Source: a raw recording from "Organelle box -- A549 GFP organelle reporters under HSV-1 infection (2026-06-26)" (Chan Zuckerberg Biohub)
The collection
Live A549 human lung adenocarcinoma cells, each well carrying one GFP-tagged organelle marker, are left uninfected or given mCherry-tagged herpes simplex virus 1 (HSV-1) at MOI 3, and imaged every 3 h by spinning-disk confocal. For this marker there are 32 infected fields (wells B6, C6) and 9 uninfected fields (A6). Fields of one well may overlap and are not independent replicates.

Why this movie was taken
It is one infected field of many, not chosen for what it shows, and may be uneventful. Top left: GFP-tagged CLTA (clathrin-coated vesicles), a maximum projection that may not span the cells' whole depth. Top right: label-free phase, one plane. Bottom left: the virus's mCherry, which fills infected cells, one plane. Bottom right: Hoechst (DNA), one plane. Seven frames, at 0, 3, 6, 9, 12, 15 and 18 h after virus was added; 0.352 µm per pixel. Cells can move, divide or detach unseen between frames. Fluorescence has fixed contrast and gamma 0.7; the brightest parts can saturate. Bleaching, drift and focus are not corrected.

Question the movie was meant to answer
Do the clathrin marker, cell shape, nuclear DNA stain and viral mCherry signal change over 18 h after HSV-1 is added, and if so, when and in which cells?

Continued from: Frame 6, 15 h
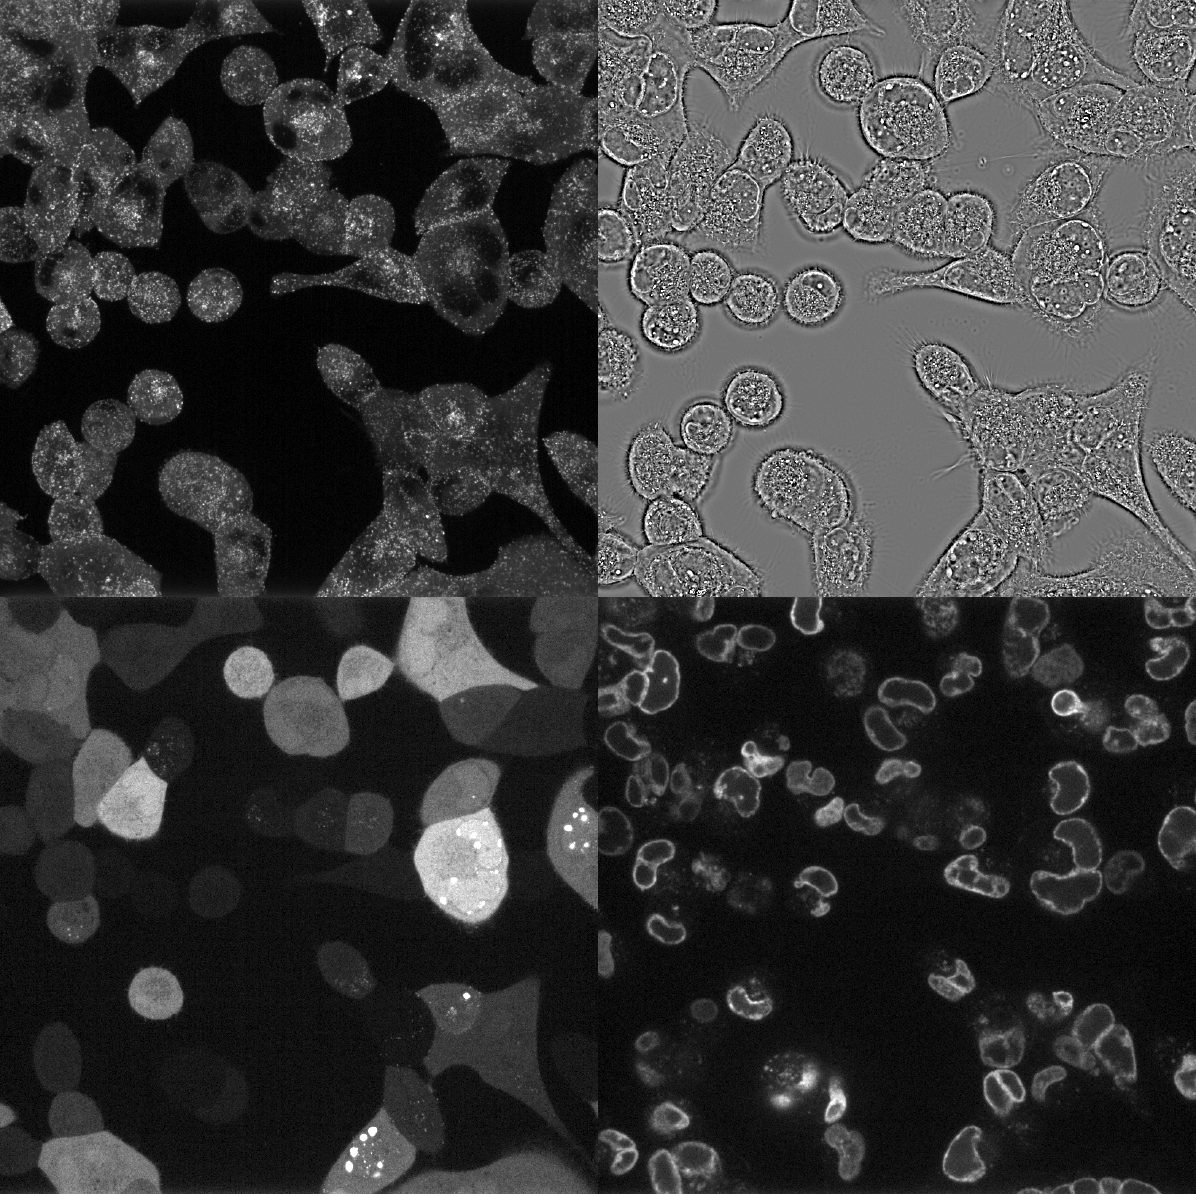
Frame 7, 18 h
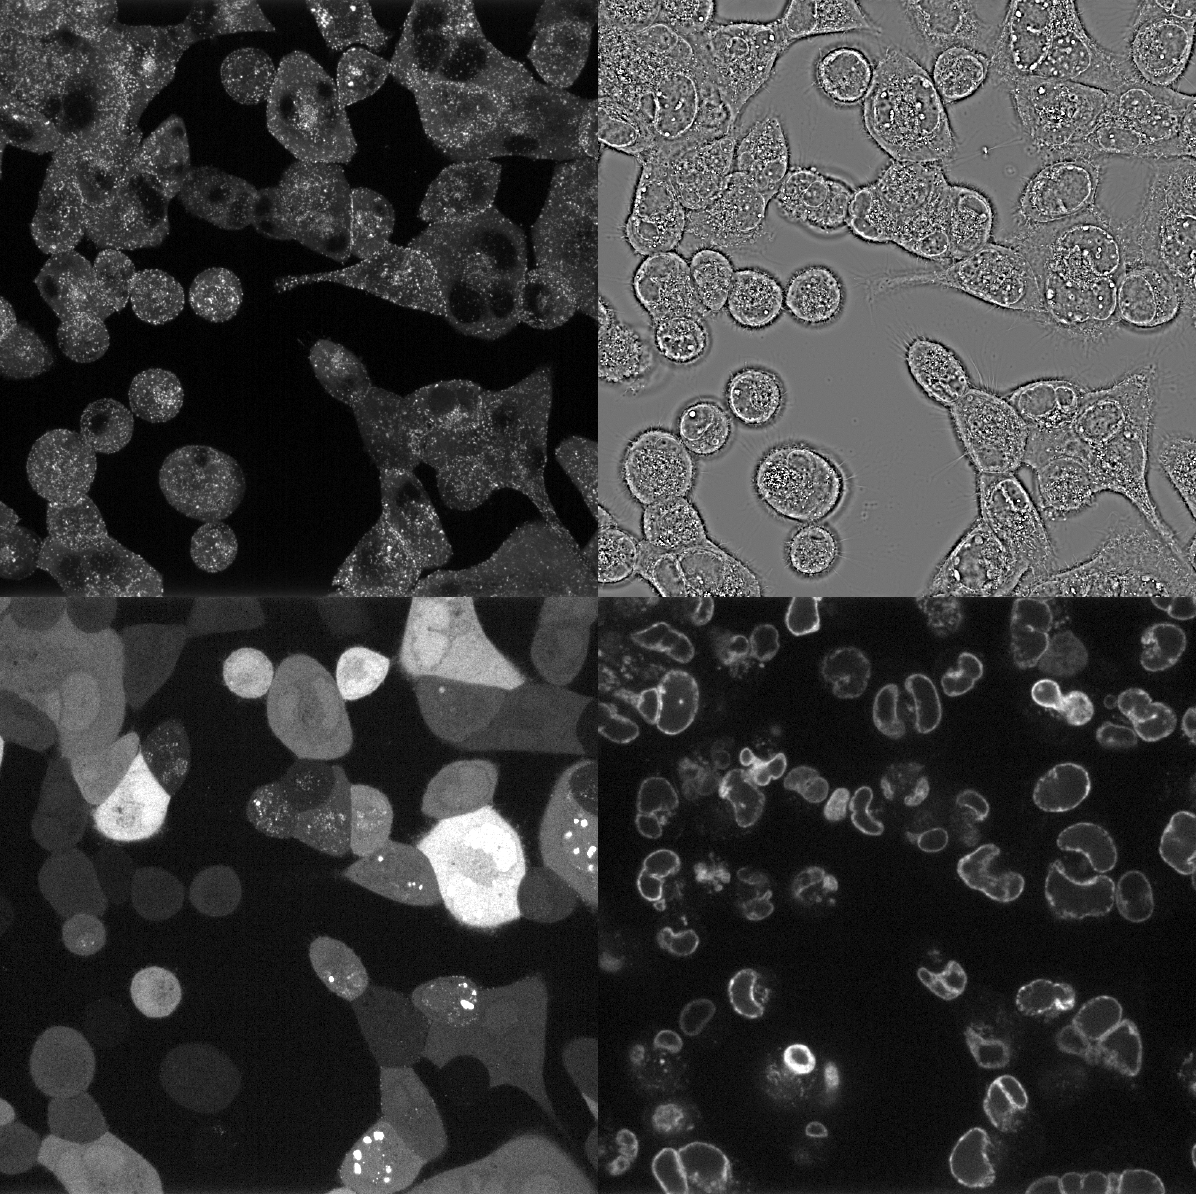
Infection is still advancing, mostly by late cells catching up. The tapered cell beside the brightest cell went from barely detectable to moderate mCherry with several bright spots, and the finely spotted central cluster gained both diffuse signal and spots. Some early bright round cells rose only slightly, suggesting their expression is levelling off. The brightest cell is near saturation, so its nuclear spots can no longer be followed.

Several nuclei are fuller ovals with rim-confined Hoechst, probably swollen by viral replication compartments, though rotation could contribute; nuclei do enlarge by 12–16 h in infected Vero cells [PMC6832731]. The cell with the shrunken bright nucleus has rounded up and remains only weakly mCherry-positive, and its Hoechst now forms a sharp, compact bright ring. Condensation in a dying cell is the likeliest reading, though death itself is not reported.

Shape changes run both ways: the binucleate cell elongated and parts of the islands flattened. CLTA puncta persist throughout, but juxtanuclear patches are weaker in some cells. Uninfected cells still show distinct patches at this time, so ongoing culture alone does not explain the loss. Loosened trans-Golgi is possible, but detachment by itself disperses trans-Golgi in fibroblasts [PMC6127727], so a direct viral effect on clathrin cannot be separated from rounding.

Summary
HSV-1 redirects a host cell's gene expression, nucleus and membranes to making virus. These A549 cells began as a nearly continuous sheet, with CLTA in scattered puncta and juxtanuclear patches. By 6 h the sheet was retracting and many cells had become compact, with only a trace of mCherry in about five cells; one cell had probably divided. At 9 h viral expression was clear in a minority of cells, and about a third of measurable nuclei had Hoechst confined to a rim around a darker interior, probably because viral replication compartments had displaced host chromatin. From 12 to 18 h, mCherry strengthened and reached most cells, while hollow nuclei became common; nuclear-region spots, first seen at 9 h, grew and spread to more cells. The late-positive cells could reflect slow primary or secondary infection. Cells gathered into islands and isolated spheres, though some later re-flattened or elongated. One weakly positive cell rounded as its nucleus condensed, and probably was dying. CLTA puncta persisted throughout, showing that clathrin assemblies remained, although trafficking rate was not measured. Most cells still looked intact at 18 h, so widespread lysis was not seen.

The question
Largely answered. mCherry clearly changed: undetectable at 0 and 3 h, a trace in about five cells at 6 h, about a fifth of the cell area at 9 h, over half at 12 h and most cells by 18 h, unevenly. Hoechst became rim-confined, with ambiguous rims at 6 h, clear examples at 9 h and more than half of measurable nuclei by 15–18 h, including in dim cells. Cell cover fell from about 92% to 57%; retraction was widespread by 6 h and affected cells without detectable mCherry. Two other infected fields, one from a second well, changed similarly. Three uninfected fields from one well instead filled in, kept dividing and almost never showed hollow nuclei. They began sparser, but this supports assigning retraction and chromatin displacement to the infected condition. CLTA remained punctate; juxtanuclear patches became weaker in some infected cells while uninfected cells kept distinct ones. That difference is modest, and rounding, density and focus confound it, so a direct effect on clathrin is not shown.

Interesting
1. Some cells rounded, or had hollow nuclei, before strong mCherry. The reporter may lag infection, or rounding may be an early response to the inoculum; imaging alone is unlikely, because uninfected fields did not retract. I am confident that rounding can precede strong reporter, but not that it precedes the first viral expression. Imaging every 15 min with an immediate-early reporter, alongside mock and UV-inactivated virus, would separate these.

2. mCherry spots ranged from a few large bodies to many fine ones, independent of overall brightness. They could be replication or assembly sites, or aggregates of the tagged protein. Their presence from 9 h is clear, their identity unknown. Three-dimensional imaging with ICP8 and capsid staining, with and without a viral DNA polymerase inhibitor, would test this.

3. Two touching round cells at 9 h were apparently replaced by one larger cell with two nuclei, present at 12 h and still binucleate at 18 h. Viral glycoprotein-driven fusion is possible; my confidence is low, because unseen movement between frames could mislead. Frequent imaging of mixed cells with two cytoplasmic labels, with glycoprotein-B-null virus as a control, would test it.

